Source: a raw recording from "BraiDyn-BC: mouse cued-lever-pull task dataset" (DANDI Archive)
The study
Water-restricted, head-fixed mice learned over 15 sessions to pull a lever with the right forelimb within 1 s of a tone and hold it for water, while the dorsal cortex was imaged. The collection was made to relate cortex-wide activity to movement and to behavioural change during learning.

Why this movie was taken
One of many sessions; the excerpt was not chosen for what it shows. Awake male VGluT1-Cre::Ai162 mouse, training day 2. GCaMP6s in excitatory neurons reports population calcium, not single cells, through intact skull. Left: blue-excited fluorescence, fixed contrast. Right: blue minus violet dF/F against each pixel's 25th percentile in the clip, -10.7% (black) to +28.0% (white); some blood-flow signal may remain on vessels. Olfactory bulbs at top, visual cortex at bottom, left hemisphere on the left. 199 frames, about 0.3 s apart (9 raw frames averaged), 0-59.4 s; faster events are blurred. Scale not recorded. Tones (0.2 s) with successful pulls: 3.8, 18.2, 40.4 s; water: 4.0, 19.1, 40.6 s. Lever-pull bouts and licks also occur between trials; longest pull bouts 4.0-9.0 and 40.6-45.2 s. Body movement was logged by load sensor.

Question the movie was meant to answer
Does cortical activity change around tones, pulls, licks, water or other movement, and if so where and when?

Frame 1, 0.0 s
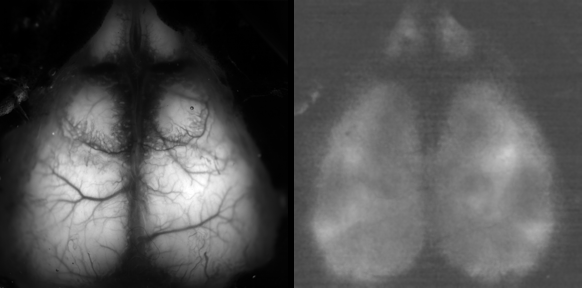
The dorsal cortex of an awake mouse is already moderately active before the first tone. Excitatory neurons fill both hemispheres, linked by thalamic input, long-range cortical axons and callosal fibres. Firing admits calcium, which GCaMP6s binds and brightens over a few hundred milliseconds, so each patch reports pooled activity of many cell bodies and their processes. Frontal motor areas help plan and drive licking and limb movement, somatosensory areas behind and lateral to them receive touch and proprioception, and visual cortex lies at the back. The left hemisphere mainly controls and senses the right, pulling forelimb. On day 2 the tone–pull–water association is probably still weak, and the test is whether these areas respond to tone, movement or reward.

Most cortex now sits modestly above each pixel's low-activity reference. Neurons in anterolateral, probably somatosensory, cortex are more active, especially in the right hemisphere, and a paired patch is raised at the posterolateral margin, near the auditory–visual border. The olfactory bulbs are also slightly raised. This rough bilateral symmetry fits shared arousal or callosal coupling. The right-sided excess may reflect whisker, facial or limb input, though a single frame cannot identify its cause. The raw fluorescence mostly shows indicator expression, skull transparency and absorbing vessels rather than current activity.

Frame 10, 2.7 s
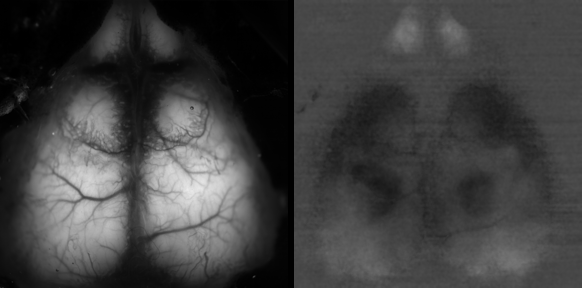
Before any tone has sounded, excitatory neurons across both hemispheres go through a rise and fall in activity that surrounds a brief, uncued lick. At 0.6 s frontal activity dips while paired somatosensory and posterolateral patches stay active. Frontal, probably motor, cortex rises at 0.9 s, just before or as the tongue touches the spout (1.1–1.3 s). By 1.2–1.8 s calcium is raised across most of the cortex, most strongly in central-lateral somatosensory areas, with visual cortex joining strongly by 1.8 s. The signal then collapses within about a second. Frontal and anterolateral cortex and a paired central patch, probably limb or trunk somatosensory cortex, now sit below their low-activity reference, while visual cortex and the olfactory bulbs remain raised.

The lever is not pulled, but the load sensor reads above the session average in the first two seconds and then falls to a tenth of it, so the collapse comes as the mouse goes still. Shared thalamic, callosal or neuromodulatory drive could link the near-symmetrical areas, and movement probably engages it; the tone cannot be the cause. The lingering visual signal suggests regions disengage separately. Falling firing and calcium clearance probably explain most of the drop, though residual blood absorption could deepen it. The right-sided excess in anterolateral cortex disappears at 0.6 s but returns from 1.2 s and lasts into the collapse, so it may reflect a recurring one-sided input.

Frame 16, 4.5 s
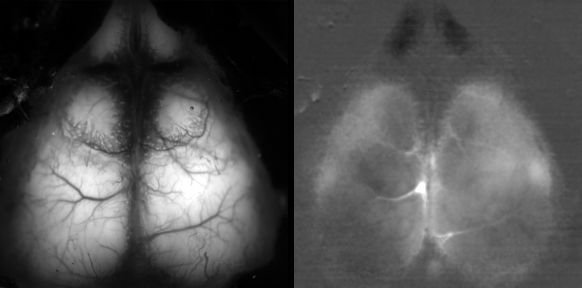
The cortex swings from its deepest quiet so far to broad activation as the first trial begins. The earlier collapse had not ended at 2.7 s: excitatory activity keeps falling until 3.3–3.6 s, most deeply in paired central, probably limb or trunk somatosensory cortex and anterolateral cortex. The mouse is nearly motionless in these seconds, which fits a loss of movement-related drive and sensory feedback. Around the 3.8 s tone and 4.0 s pull, frontal, probably motor, and far-lateral cortex recover first (3.9 s), while the central patches lag by about 0.3 s. By 4.2 s, with water, licking and the pull under way, frontal, lateral and posteromedial cortex are raised on both sides. Motor drive, sensory feedback and arousal could all contribute, and 0.3 s averages cannot separate a response to the tone from the pull that follows 0.2 s later. Activity is not stronger in the left hemisphere, opposite the pulling limb; right lateral cortex leads, and by 4.5 s right anterolateral somatosensory cortex is well ahead of left.

The olfactory bulbs drop below reference before the tone, so their decline started independently.

At 4.5 s, the midline sinus and its tributary veins flare abruptly, in the raw fluorescence as well. The brain does not shift sideways, so a change in blood volume as the body moves vigorously is more likely than image displacement or neuronal calcium, and it makes small cortical differences less certain.

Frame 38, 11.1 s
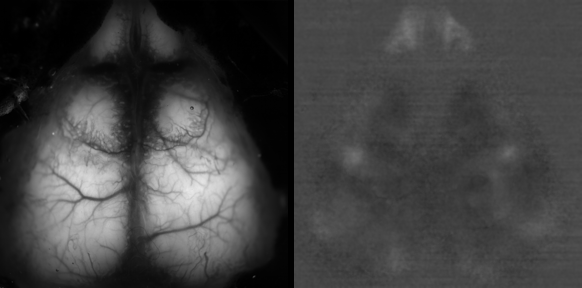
Sensorimotor cortex stays engaged through the long bout of pulling and licking, then quiets after both end at 9.0 s. Body movement is also far above average throughout. By 5.7–6.6 s excitatory neurons in central-lateral, probably limb and trunk somatosensory, cortex are strongly active, with the right side leading and the left becoming more nearly matched by 7.8 s. That excess lies on the same side as the pulling limb, so right-forelimb drive alone does not explain it; left-limb bracing or other body movement probably contributes. From 8.4 to 9.0 s, in the last part of the bout, frontal and anterolateral cortex on both sides strengthen to their highest level so far. The mouse is still on the lever and spout as this surge builds, so a stronger pull or lick, preparation for release, or a postural shift would all fit.

Activity is weaker but still broad at 9.9 s, then falls close to reference by 11.1 s, as movement stops, firing drops and calcium clears. Small paired lateral foci remain, perhaps reflecting orofacial or limb input. The olfactory bulbs, raised again by 5.1 s, remain above reference, so they do not follow the cortical shutdown.

The venous flare is largely gone by 6.3–6.6 s while cortical activity persists, separating the two signals.

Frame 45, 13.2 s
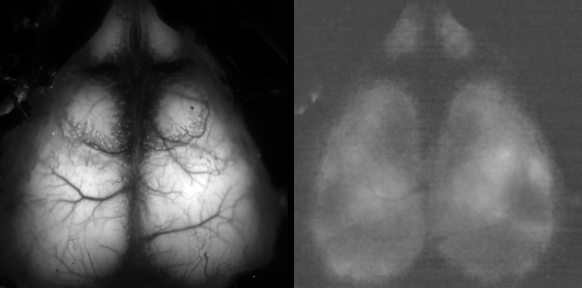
The cortex repeats its quiet-then-recruitment cycle with no tone or water due, but with an uncued pull (11.9–12.8 s) and licks (12.0–12.6 s). The sequence seen around 3.3–4.2 s therefore does not need a trial, and self-initiated movement is its likely companion. The shutdown had not finished at 11.1 s. Excitatory activity drops well below reference by 11.4–11.7 s, deepest in anterolateral and paired central, probably limb or trunk somatosensory, cortex, and the small lateral foci fade. Medial frontal cortex falls least.

Recovery is quick. All areas start upward in the same 0.3 s as the pull; frontal, probably motor, cortex is above reference first at 12.0 s because it climbs sooner and from a shallower trough. Central and far-lateral patches are active by 12.6 s, with the right lateral patch strongest. By 13.2 s activity is broad and again strongest in right somatosensory cortex, while the lateral patch is already weakening. Frontal lead followed by somatosensory activity would fit motor drive and its sensory feedback, but arousal that rises with movement could also recruit areas unevenly.

The olfactory bulbs dim later, around 12.0–12.3 s, and recover by 13.2 s, so they follow the cycle loosely rather than ignoring it.

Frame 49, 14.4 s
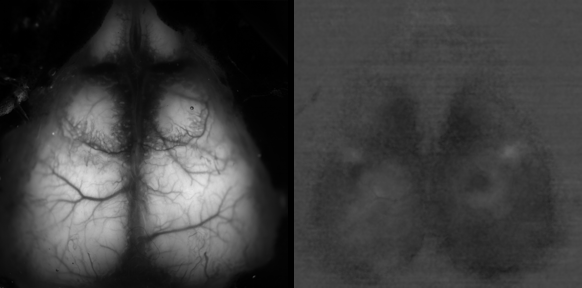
The cortex shuts down again about a second after the uncued pull and licks end, but this time frontal cortex quiets before somatosensory cortex. Excitatory activity in central-lateral, probably limb and trunk somatosensory, cortex holds at 13.5 s and stands out more, still stronger on the right, alongside paired posterolateral bands. By 13.8 s medial frontal cortex and right visual cortex have faded, while somatosensory and left visual cortex stay raised. Activity continues to fall at 14.1 s, and by 14.4 s medial frontal cortex is among the deepest areas below reference. In the 11.4–11.7 s trough it fell least, so the cycle has no fixed order of disengagement.

Within right central cortex a small core quiets first, leaving a ring of weaker decline, perhaps because neighbouring body-part representations lose drive at different times. Small paired anterolateral foci outlast the rest, although the lever is no longer being pulled; continuing orofacial or limb input, or slow calcium clearance, could sustain them. Such local, bilateral persistence suggests sensory or motor drive on top of a global state change, such as falling arousal. The olfactory bulbs stay raised through 13.8 s, then fade to near reference.

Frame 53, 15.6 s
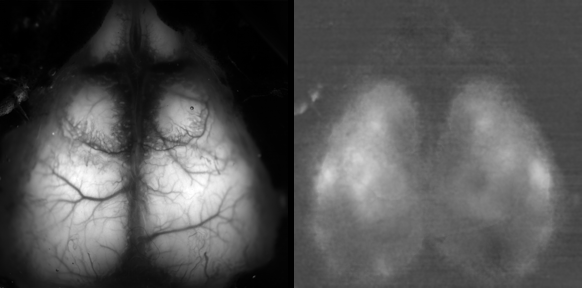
The cortex reaches the bottom of its shutdown and restarts within a second, around a very short pull (14.9 s) and lick (15.2 s), this time with the left hemisphere gaining the advantage. Excitatory activity is lowest at 14.7 s, with only a faint right anterolateral focus left. By 15.0 s frontal, probably motor, cortex, paired lateral patches and posteromedial cortex recover together, while paired central-lateral cores stay suppressed. The right core, which quieted early, is still lagging at 15.6 s, so local circuits there probably lack drive even as the wider network re-engages.

Both far-lateral patches are strong by 15.3 s, consistent with orofacial input around the lick. By 15.6 s left central-lateral, probably limb somatosensory, cortex is clearly more active than its right counterpart. This is the first clear and sustained reversal of the right-sided bias, and it fits right-forelimb movement and its feedback: in other mice, passive displacement of a forelimb activates forelimb somatosensory and motor cortex of the opposite hemisphere [PMC10097678]. No tone or water is due, so the pull was self-initiated. Visual cortex joins weakly, mainly on the left.

The olfactory bulbs stay below reference through 15.3 s while the cortex rises, so the two are not driven in lockstep.

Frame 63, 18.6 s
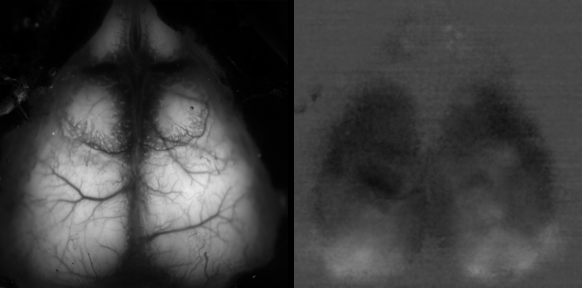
Activity withdraws from frontal cortex, passes to visual cortex and then shuts down, with the second tone sounding during the fall. The left-sided advantage peaks at 15.9 s and is brief: by 16.2–16.5 s central-lateral, probably limb and trunk somatosensory, cortex is nearly matched across hemispheres, and frontal cortex has faded close to reference. Somatosensory cortex holds at a moderate level while excitatory neurons in visual cortex activate strongly on both sides by 17.1 s and peak around 17.7 s, more strongly on the left. This precedes the 18.2 s tone, so the tone did not cause it. No pull or lick is logged after 15.2 s either, so visual input, arousal or a body, eye or facial movement that the lever and spout do not register could drive it.

Somatosensory activity collapses from 18.0 s and frontal cortex sinks with it. By 18.6 s both lie below reference, deepest in the left central core, while visual cortex stays weakly raised, much as before the first tone. No broad tone response is visible: with no pull or lick yet logged, activity goes on falling through the tone and the next 0.4 s, including in posterolateral cortex near the auditory areas, though slow calcium clearance could mask a small response. Residual blood absorption darkens the left central vein, so some of the nearby dip may be vascular.

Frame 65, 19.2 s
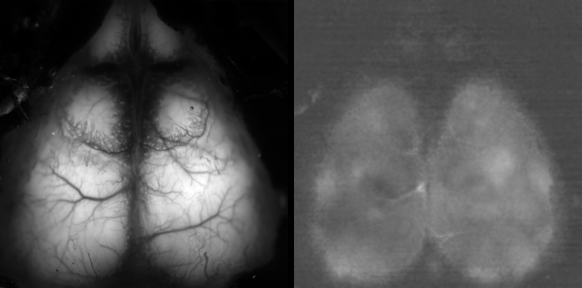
The cortex switches from quiet to broad activation as the second trial reaches its pull, licks and reward, all at 19.1 s. At 18.9 s excitatory neurons recover unevenly: right medial frontal, probably motor, cortex and a right posterolateral patch rise first, while left lateral cortex and the left central core stay suppressed. By 19.2 s both hemispheres are raised, strongest in right central-lateral, probably somatosensory, cortex and along the lateral margins, with the left core still lagging.

Broad recruitment comes about 1 s after this tone but within about 0.4 s of the first, and close to the pull both times. The uncued pulls at 11.9 and 14.9 s brought similar recruitment without tone or water. Activity therefore follows the movement better than sound or reward, although pulling and licking come too close together to separate here. The right-sided lead again argues against right-forelimb drive alone.

The midline sinus and tributary veins flare again, as at 4.5 s. This recurrence as a cued pull begins suggests a blood-volume change with movement, which may inflate some of the widespread rise.

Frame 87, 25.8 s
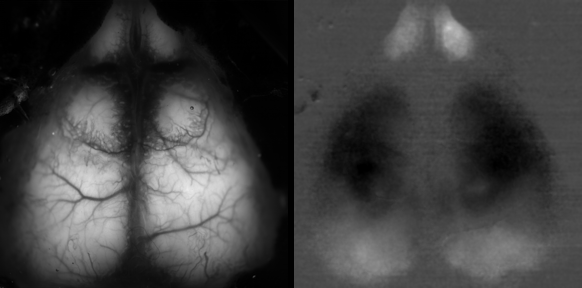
After the second reward, activity settles into somatosensory cortex for several seconds of pulling and drinking, then moves to visual cortex as the front shuts down. At 20.4 s, as the first pull ends, excitatory neurons are active almost everywhere, most strongly in right central-lateral, probably limb somatosensory, cortex. By 21.3–22.5 s the hemispheres are better matched and activity concentrates in paired central-lateral fields, while frontal cortex fades to a lower level and a lateral band on each side stays quieter. The fields persist, weaker, at 23.7 s, after the venous flare has largely gone. A second pull (21.7–24.0 s), licking until 23.4 s and above-average body movement accompany them, so sustained limb, trunk or orofacial feedback fits better than blood alone.

The lever is released at 24.0 s. Visual cortex and the olfactory bulbs then rise together, the bulbs peaking at 24.6 s and visual cortex at 24.9 s, while the somatosensory fields hold briefly and fade after 24.9 s. By 25.8 s frontal and somatosensory cortex lie far below reference, while visual cortex and the bulbs, especially the right bulb, remain raised. Visual activation also preceded the collapses near 2 and 18 s, so this looks like a recurring state transition, possibly linked to arousal or sniffing. Neither tone, pull nor lick is needed during it.

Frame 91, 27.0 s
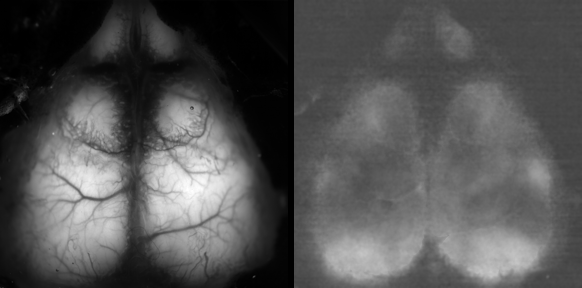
The cortex restarts from the front again without a tone or water, as the mouse pulls (26.5–27.0 s) and licks (26.6–27.2 s) on its own, but visual cortex never shuts down this time. Between 25.8 and 26.4 s, before the pull, the trough narrows: excitatory neurons in medial frontal, probably motor, cortex return to near reference while central-lateral somatosensory cortex stays deeply suppressed on both sides. Frontal cortex thus begins to recover ahead of the movement. A small island in the right trough stays less suppressed, perhaps a body-part representation that keeps some input.

By 26.7 s, within one 0.3 s step of pull onset, both hemispheres rise together and visual cortex strengthens, while the central fields lag. The right far-lateral patch stands out by 27.0 s, as in earlier restarts, alongside paired frontal foci. This repeated order suggests a self-initiated movement recruiting motor areas before somatosensory feedback builds, with arousal possibly rising alongside.

The olfactory bulbs fade throughout, the left more completely, while visual cortex brightens. Their earlier joint rise therefore does not require one sustained common drive; sniffing could change separately from visual input or arousal.

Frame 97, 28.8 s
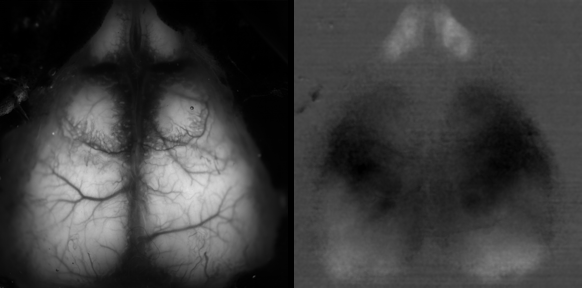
The restart lasts only about a second, little longer than the pull and licks that accompanied it, before the cortex shuts down from front to back again. No tone or water is due. At 27.6 s excitatory neurons in paired central-lateral, probably limb somatosensory, cortex are at their most active, the left slightly more strongly, as the right far-lateral patch fades. This late peak, after the lever was let go at 27.0 s, would fit lingering feedback and slow calcium clearance. By 27.9 s frontal cortex is weakening. At 28.2 s right anterolateral cortex leads the fall while visual and posterolateral cortex stay strong, and by 28.8 s anterolateral, probably orofacial and forelimb somatosensory, cortex is deepest on both sides, with body movement now well below average. Medial frontal cortex falls less; visual cortex dims but remains raised.

The olfactory bulbs brighten from 27.3 s to about 28.5 s as the cortex falls, the reverse of their fading during the restart. Separate sniffing or odour drive could explain this.

A brief flare in the midline sinus and tributary veins at 27.3 s, without reward, shows that such flares are not specific to reward; they accompany some broad activations and probably reflect blood-volume change with movement.

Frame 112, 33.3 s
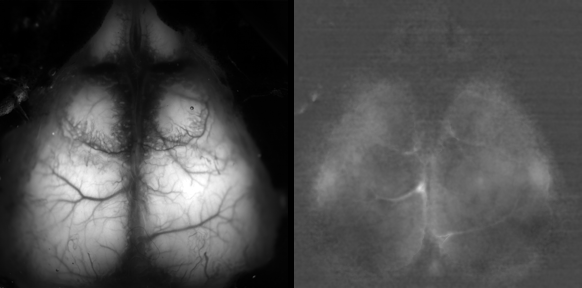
The cortex runs through two more cycles with no tone or water due, with troughs about 3 s apart (29.4 and 32.1–32.4 s), and each ends with an uncued pull (29.8–30.6 and 32.9–33.6 s). At each trough excitatory activity is deepest in paired central-lateral, probably limb somatosensory, cortex; at 32.4 s a medial frontal, probably motor, patch on each side is less suppressed. At 29.7 s, as the first pull begins, frontal cortex is already well above reference while the central fields remain silenced; recovery is broad by 30.3 s. By 31.2 s frontal cortex has faded, while visual cortex and small paired central foci stay active. The left focus is stronger and outlasts the collapse at 31.8 s, which could fit right-limb feedback after the pull. The spout logs contact through the second trough, so tongue contact alone does not keep the cortex active. By 33.3 s anterolateral and far-lateral cortex are active again, but visual cortex is not, so its participation varies.

The olfactory bulbs are raised at 28.8 and 31.2 s and dim at 30.3 and 32.4 s. This looks more like a lagged rhythm than the independence suggested earlier, perhaps shared arousal or sniffing.

The veins flare at both recoveries, so vascular change probably travels with this cycle and may add to its broad component; the focal patches are harder to explain that way.

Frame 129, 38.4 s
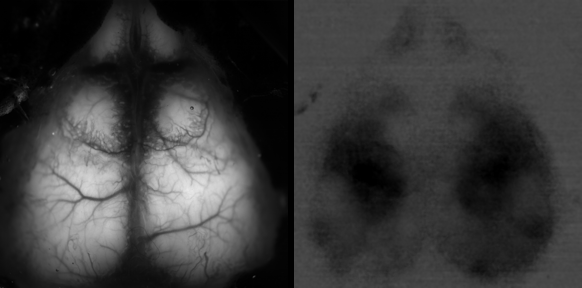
Somatosensory cortex breaks away from the global cycle for about 3 s, then gives way to another deep shutdown, with no tone or water due. Medial frontal, probably motor, cortex quiets first (34.2 s), leaving a lateral arc active on each side after the pull ends at 33.6 s. By 35.1 s frontal, far-lateral and visual cortex lie below reference, yet paired central-lateral, probably limb and trunk somatosensory, fields stay slightly above it. These are usually the deepest part of a trough, so they probably receive local drive, such as limb or postural feedback. They strengthen at 35.4 s with a short uncued pull (35.2–35.5 s) and are active together with other areas at 35.7 s. Here somatosensory cortex does not trail frontal cortex, unlike most earlier restarts. The left field has a compact core and the right a broader patch, perhaps reflecting different body-part input.

The partial recovery of other areas is already fading at 36.0 s, and frontal cortex falls below reference by 36.3–36.6 s while the fields persist through a momentary pull at 36.8 s. No venous flare accompanies this, so flares do not mark every recovery. By 37.5 s the left core has faded and visual cortex rises modestly. Lateral frontal cortex rises briefly at 37.8 s with no logged pull or lick, and by 38.4 s the same fields and anterolateral cortex are deepest, as body movement drops to a tenth of average.

The olfactory bulbs brighten at 33.9–34.2 s but stay dim through the 35.4–36.0 s recovery, weakening the lagged-rhythm idea.

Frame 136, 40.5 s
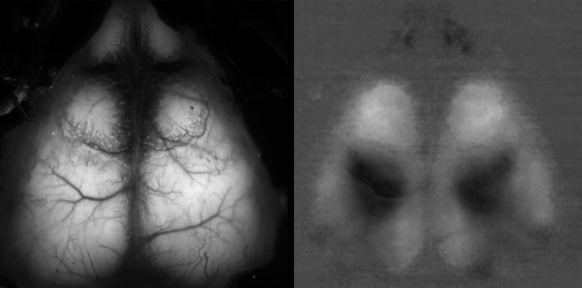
The cortex splits before the third tone: frontal, probably motor, areas become strongly active while paired central-lateral, probably limb and trunk somatosensory, cortex stays silenced. The shutdown bottoms out at 38.7 s, and a single lick contact follows at 38.9 s. A right posterolateral focus appears at 39.0 s, and by 39.3 s excitatory neurons across both frontal areas jump well above reference. They stay raised for about 1.1 s before the 40.4 s tone, so it did not start them. The lever is not pulled in that time and the load sensor shows an almost still mouse at 38–40 s, so limb movement is a poor explanation; the aftermath of the lick, preparation or rising arousal could contribute. In other mice trained to wait before licking, activity during movement-free delays was confined to a small frontal region [PMC8285666]. Restarts have led from the front before, but not with such a prolonged lag in the central fields, which suggests little limb feedback yet. Blood absorption left by their earlier long activation could deepen that dip.

Far-lateral cortex joins on both sides at 39.3 s, falls back on the right, and strengthens there again by 40.2 s. At 40.5 s, around tone and the 40.6 s pull, frontal and posteromedial activity strengthens modestly and the central fields begin to lift. With the pull 0.2 s behind the tone, no distinct tone response can be picked out. The olfactory bulbs stay below reference throughout.

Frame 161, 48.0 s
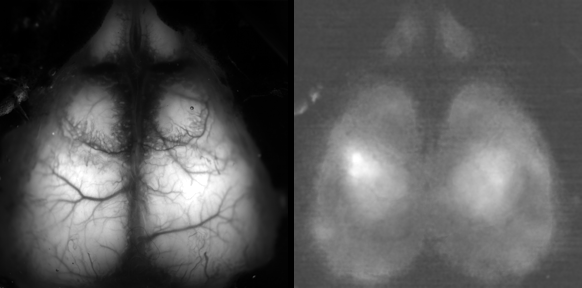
Somatosensory cortex takes over from frontal cortex during the third trial's pull and reward, much as in the first long bout. The silenced central fields cross above reference by 40.8 s, within about 0.3 s of the pull at 40.6 s, and go on rising while the frontal, probably motor, activity weakens from 41.4 s. This speed fits input arriving with the movement. By 42.9 s frontal cortex is near reference, but paired central-lateral, probably limb and trunk somatosensory, fields and a right far-lateral patch are active. Sustained limb, postural or drinking feedback could explain this, as pulling continues to 45.2 s and spout contact throughout.

Broader activity returns by 44.4 s, with the right field leading, and a compact right anterolateral focus peaks at 45.0–45.3 s as the lever is released and is still clear at 45.6 s. The right field outlasts the wider decline at 46.8 s, when right visual cortex dips just below reference, so pulling alone does not sustain it.

A new uncued pull at 46.9–47.4 s brings the cortex up again. A compact left anterolateral focus, probably forelimb somatosensory cortex, rises steeply from 47.1 s and by 48.0 s is the strongest area. Its location, opposite the pulling limb, fits right-forelimb input or drive, although it peaks after the pull has ended, so release or a limb adjustment may contribute. Its delay rules out a direct response to the tone or water.

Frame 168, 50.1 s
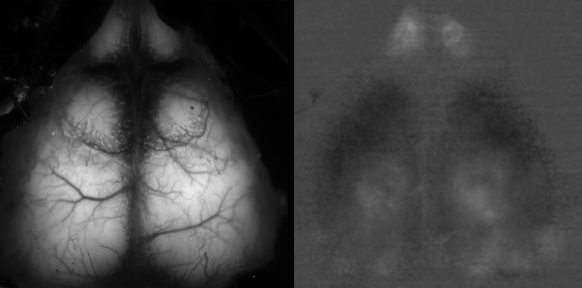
The left forelimb-area burst proves brief, and the cortex then shuts down from the front as licking ends, while somatosensory cortex holds on longest, with no tone or water due. By 48.3 s the compact left focus has already merged into the wider central-lateral field. This suits a short volley of right-limb input or motor drive after the pull that ended at 47.4 s better than a sustained hold. A right far-lateral patch, perhaps orofacial, is strongest at 48.3–48.9 s and persists at 49.2 s, in keeping with spout contact until 49.3 s. Body movement is high again, so more than one body part may be engaged.

Excitatory activity in frontal, probably motor, cortex weakens by 49.5 s and reaches reference by 49.8 s. By 50.1 s frontal and anterolateral cortex lie well below it, while the central fields, most clearly the posterior part of the right one, and parts of visual cortex remain weakly raised. Trunk or hindlimb feedback could sustain that remnant, though slow calcium clearance may contribute.

The olfactory bulbs dim at 48.6 s, then brighten as the cortex falls, as near 28 s. The venous flare at 48.3 s is mostly gone by 49.2 s, so it cannot explain the persistent fields.

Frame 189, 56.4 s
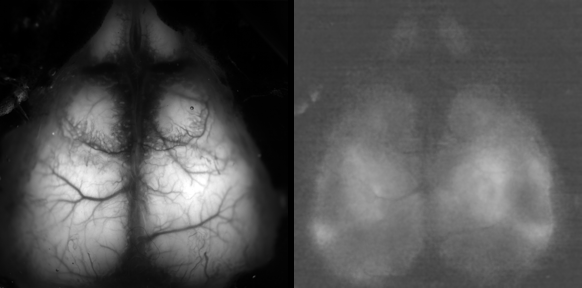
The cortex completes one deep cycle and then shallower ones, with no tone or water due, and each main recovery comes with an uncued pull and licks (pulls 51.3–52.0 and 54.3–55.7 s). By 51.0 s, just before the first pull, excitatory neurons in paired central-lateral, probably limb and trunk somatosensory, cortex are strongly suppressed, deepest on the left, while frontal, probably motor, cortex is already near or slightly above reference. Both regions are active at 52.2 s, along with a right far-lateral patch.

By 53.4 s frontal and anterolateral cortex has shut down, but a compact focus persists in the posterior left central field, with a weaker right partner. The stronger remnant was on the right at 50.1 s, so this perhaps reflects changing hindlimb or trunk input. Anterolateral cortex is lowest at 53.7 s, and at 54.3 s most cortex is near reference, without the usual deep central trough.

Frontal cortex lifts from 54.0 s, and all but visual cortex is clearly active by 54.6–54.9 s as the second pull proceeds. Activity sags at 55.2–55.5 s, when visual cortex dips below reference, then returns as the pull ends. By 56.4 s it is broad, strongest in right somatosensory cortex and paired posterolateral foci, possibly near auditory areas, though no task tone explains them. A patch outside the brain brightens in step with the whole cortex, as light scattered from the brain would, so it is no sign of separate movement.

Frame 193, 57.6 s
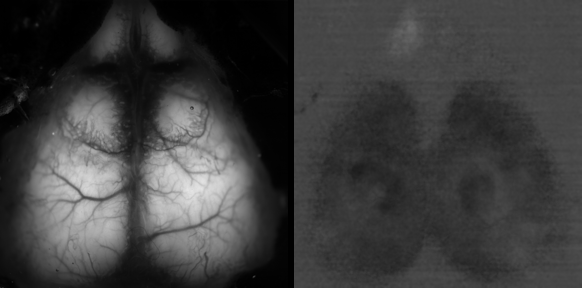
The cortex shuts down from front to back again, after the pull (to 55.7 s) and licks (to 56.0 s) have ended and with no tone or water due, and this time visual cortex goes down with the rest. Frontal, probably motor, cortex weakens at 56.7 s and reaches reference by 57.0 s, its medial part slightly below. Paired central-lateral, probably limb and trunk somatosensory, fields and posterolateral foci stay active, while lateral, perhaps whisker, cortex between them falls early. Most of the remaining activity then vanishes between 57.0 and 57.6 s, probably through widespread loss of firing plus calcium clearance.

The right central core again quiets before its surrounding ring, as near 14 s, so this probably reflects repeatable local circuitry or input. A tiny left focus persists until 57.3 s, but it lies at a vein fork and may be partly vascular.

Both olfactory bulbs brighten at 56.7 s, but only the left stays clearly raised, perhaps through uneven nostril airflow.

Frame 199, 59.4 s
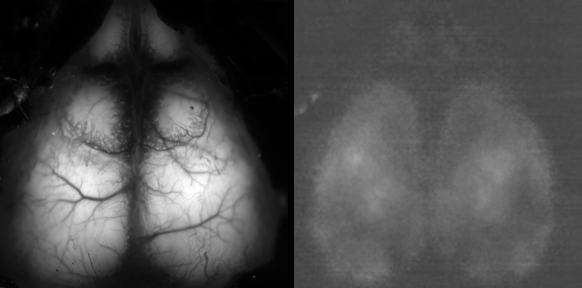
The cortex finishes its shutdown and restarts in a front-to-somatosensory sequence around an uncued pull (58.6–59.0 s) and licks (58.6–58.9 s). Excitatory activity bottoms out at 58.2 s, deepest in anterolateral and paired central, probably limb and trunk somatosensory, cortex, while medial frontal cortex is relatively spared. Frontal, probably motor, cortex recovers at 58.5 s, as the pull begins, and is clearly active by 58.8 s, joined by a far-lateral patch that this time leads on the left. The central cores catch up by 59.1 s. By 59.4 s the central-lateral fields and a compact left anterolateral focus dominate as frontal and far-lateral activity weakens.

This relay of under a second fits a self-initiated movement followed by limb feedback, with arousal perhaps rising alongside. The left anterolateral focus lies opposite the pulling limb, but the two hemispheres differ only slightly. The midline sinus does not flare, so a venous flare cannot explain the relay.

The olfactory bulbs are dim during recovery and return only at 59.4 s. Across the clip, such cycles need no tone or reward but nearly always come with a pull, lick or both; a distinct tone response was never isolated.

